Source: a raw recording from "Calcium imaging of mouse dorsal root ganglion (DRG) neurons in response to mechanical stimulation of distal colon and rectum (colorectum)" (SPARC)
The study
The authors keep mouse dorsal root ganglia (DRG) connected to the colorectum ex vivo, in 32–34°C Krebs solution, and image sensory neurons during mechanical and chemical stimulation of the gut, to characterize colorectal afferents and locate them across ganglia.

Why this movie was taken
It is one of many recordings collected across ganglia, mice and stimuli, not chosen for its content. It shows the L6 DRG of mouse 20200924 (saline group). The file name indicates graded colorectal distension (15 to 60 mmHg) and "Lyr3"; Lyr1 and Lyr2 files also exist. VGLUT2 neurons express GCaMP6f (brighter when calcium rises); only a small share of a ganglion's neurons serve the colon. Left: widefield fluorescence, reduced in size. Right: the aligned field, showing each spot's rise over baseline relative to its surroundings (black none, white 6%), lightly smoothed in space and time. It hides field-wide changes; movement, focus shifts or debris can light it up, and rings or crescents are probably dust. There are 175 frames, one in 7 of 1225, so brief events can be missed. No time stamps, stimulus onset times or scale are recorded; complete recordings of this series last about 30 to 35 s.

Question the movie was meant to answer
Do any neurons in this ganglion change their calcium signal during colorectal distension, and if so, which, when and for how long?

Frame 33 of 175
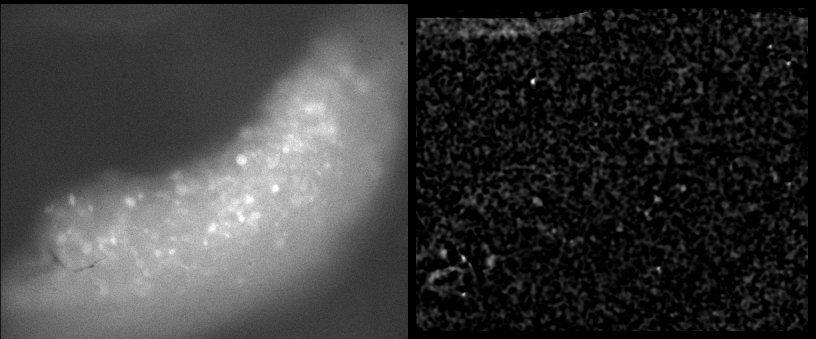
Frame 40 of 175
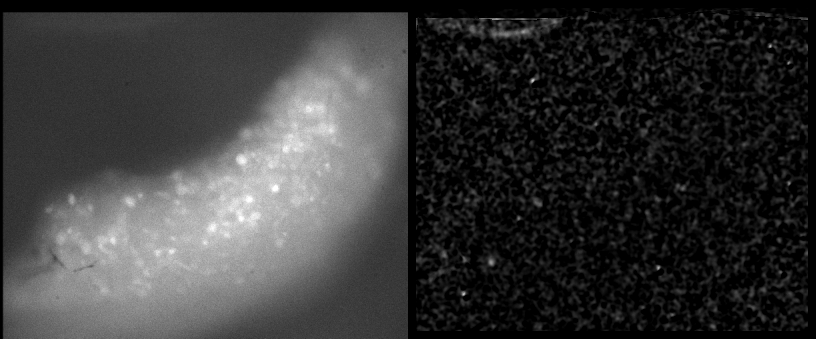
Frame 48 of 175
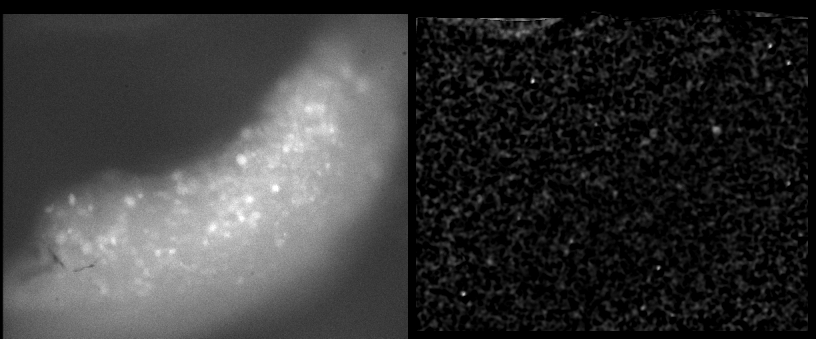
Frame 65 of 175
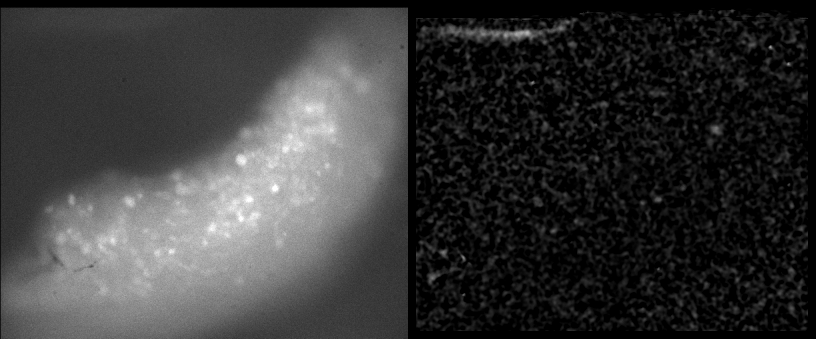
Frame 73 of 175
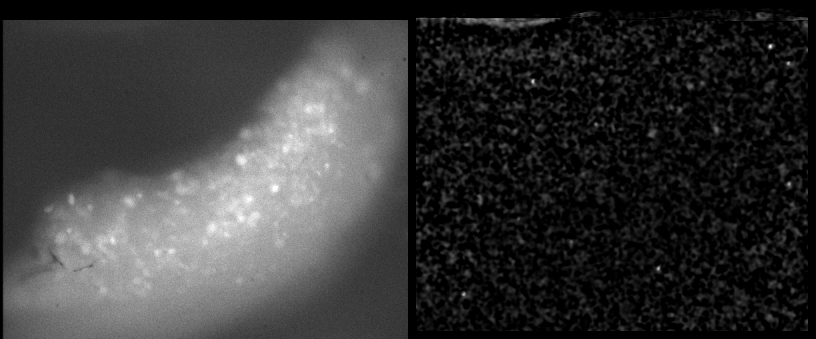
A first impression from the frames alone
Discrete transients recur about once a second in one neuron, and the first comes sooner after the second slide. Seen: compact rises of a few percent recur at the same soma (clear near frames 30, 45 and 50; the notes list about 19, 24, 30, 44, 50, 56 and 66). Within each hold they are 5-6 frames apart, roughly 1 s for a 30-35 s recording. The first rise comes about 11 frames after the first slide but only about 4 after the second, larger one, and another comes about 2 frames after the second return slide. Known: single spikes or short bursts give separable GCaMP6f transients at this rate. Inference: a low-threshold colonic afferent could fire sooner when stretch is larger, or a near-regular spontaneous pacemaker could be shifted in phase by each slide. The notes report that the same soma lights up soon after the first slide in two companion recordings, which favours a link to the gut. Two latencies are not a trend.

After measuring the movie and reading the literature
Gut-linked neuron flashes, but no proven rhythm
One dim sensory neuron really does flash repeatedly during weak gut stretching, and in two of three recordings it responds within about half a second of the first, mildest stretch, but neither a steady rhythm nor a quicker start with larger stretch is supported.

What the claim needed and lacks comes first. A rhythm needs more than three clear peaks per hold and a recording without distension; the first test found no periodicity beyond random trains or control tissue, the second cannot be run. A latency trend needs to repeat; it is present in 1 of 3 recordings, and in that one the cell is already active before slide 2.

What is seen: the dim soma beside the dark fibre does flash. Raw fluorescence rises 2-5% above its surroundings near frames 19, 25, 31, 44, 50, 56 and 66 while the field is still, as a single round spot with nothing at the fibre edge. Realignment on landmarks leaves it unchanged. Fluctuation in steps 1 and 2 exceeds the 99th percentile of 164 other somata. The processed panel did not create it, since the deposited fluorescence shows it too. Keeping one frame in 7 could, however, hide faster or irregular firing and make the spacing look regular. Sizes and spacing match the single-spike transients the source laboratory describes; spike number here is untested.

A link to the gut is supported in the companions. At the same registered place the signal jumps by about 10 points at slide 1 in 2 of 3 recordings, above every control soma's 99th percentile of under 4. Slide 1 comes ten frames later in one of them and the jump moves with it. In the main recording there is no such jump, and jumps at slides 2-4 never leave the control range (0 of 9). Bursts without a slide occur late in all three recordings, so some firing is ongoing or driven by gut contraction. The best account is a low-threshold colorectal afferent with extra ongoing firing; mechanism is untested.

I considered whether it prefers gentle stretch. Jumps fall across steps in both companions, and a decaying rise follows release in 6 of 12 releases. But step 4 is clearly quiet in only 1 of 3 recordings, the main recording is busier in step 2 than step 1, the largest step also shifts focus, and pressure always rises with time. This stays a lead at about 15%.

The nearest known work, PMC6513768, describes many low-threshold colorectal neurons seen the same way, responding from the lowest pressure. This is one neuron in one mouse: another example of a known kind, with the rhythm unproven and the latency trend not supported.

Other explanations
1. Fibre-edge movement or refocusing. For: tissue slides; sharpness correlates 0.41 in hold 2. Against: transients occur while the field is still, one round spot away from the fibre, realignment changes nothing. Below 3% for the transients.
2. Spontaneous pacemaker phase-reset by slides. For: late bursts without a slide in 3 of 3 recordings; no slide-1 jump in main. Against: large jump tied to slide 1 in 2 of 3; no significant periodicity. As sole account about 8%; ongoing firing added to stretch responses is likely. A no-distension recording is needed and is not available.
3. Graded latency. For: 11 then 4 frames in main (1 of 3). Against: companions; ongoing firing before slide 2. About 5%.
4. Inverse pressure tuning (weaker at higher pressure, firing on release). For: slide jumps fall in Lyr2 (10.5, 4.4, 1.1, -5.4) and Lyr1 (10.4, 2.2, -4.4, -7.8); a decaying rise at release exceeds the control 99th percentile in 6 of 12 releases (main 2, Lyr1 3, Lyr2 1), after step 4 in 2 of 3. Against: main shows no such fall of jumps (0.4, 0.3, -0.3, 1.0) and more activity in step 2 than 1; step 4 is clearly quiet in only 1 of 3 (Lyr2 SD 0.58, 99th percentile 0.83; main 0.83 vs 0.84, Lyr1 1.30 vs 1.28); Lyr2 fluctuation does not fall over steps 1-3 (1.78, 1.66, 1.65); 6 of 12 releases show nothing, and Lyr1 release 1 goes down. Optical offsets of SD 2-5 points in control somata at step 4 cover the negative jumps. About 15%.
5. Adaptation or run-down. Fits falling jumps in the companions; inseparable from pressure, which always rises with time. About 45% as contributor.

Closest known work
Nearest: PMC6513768 (passages opened): same laboratory and method, 791 colorectal neurons; GCaMP6f resolves single spikes up to 4 Hz; LT cells respond from the lowest pressure and at all four. Same: single-transient readout and low-threshold response. What is left as new: only one more example, with sparse transients during distension.
PMC7991386 (opened): same scheme; says distension firing is usually too fast to resolve.
PMC13254814 (2026 preprint, passages opened): bladder; mentions in passing a rare, unstudied class with constitutive firing inhibited by noxious stimuli. Relevant only to rival 4; different organ, and this cell is excited by the mildest step.
PMC4220011 (passages opened): mouse colon afferents adapt during, and run down over, repeated distensions; whole-nerve, minutes apart.
PMC6288476 (review, passages opened): muscular afferents have wide dynamic range and respond to contraction; bears on the late bursts.
PMC3791392 (passages opened): stretch-evoked calcium transients in rectal afferent endings, not somata.

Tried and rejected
My own first headline, that this cell prefers gentle over strong stretch, was withdrawn after counting: 1 of 3 recordings quiet at step 4, 6 of 12 releases with a rise, no fall of jumps in main. Fibre-edge motion as source of the transients (rejected). Companions as second camera of the same trial (traces differ, rejected). Periodicity against Poisson, refractory and control ROIs (no support). First sharpness correlation (0.59) included the soma; with it masked 0.41. Step-4 fall in the ratio as proof of silence: rejected, because control somata shift as much. A check gave large release-4 values because its decay window was later; the stricter test in a check is 1.7 and 3.1 in the companions, -1.2 in main. Ratio plateaus in other somata follow slides in both directions and were treated as focus/motion. Literature searches: checks.

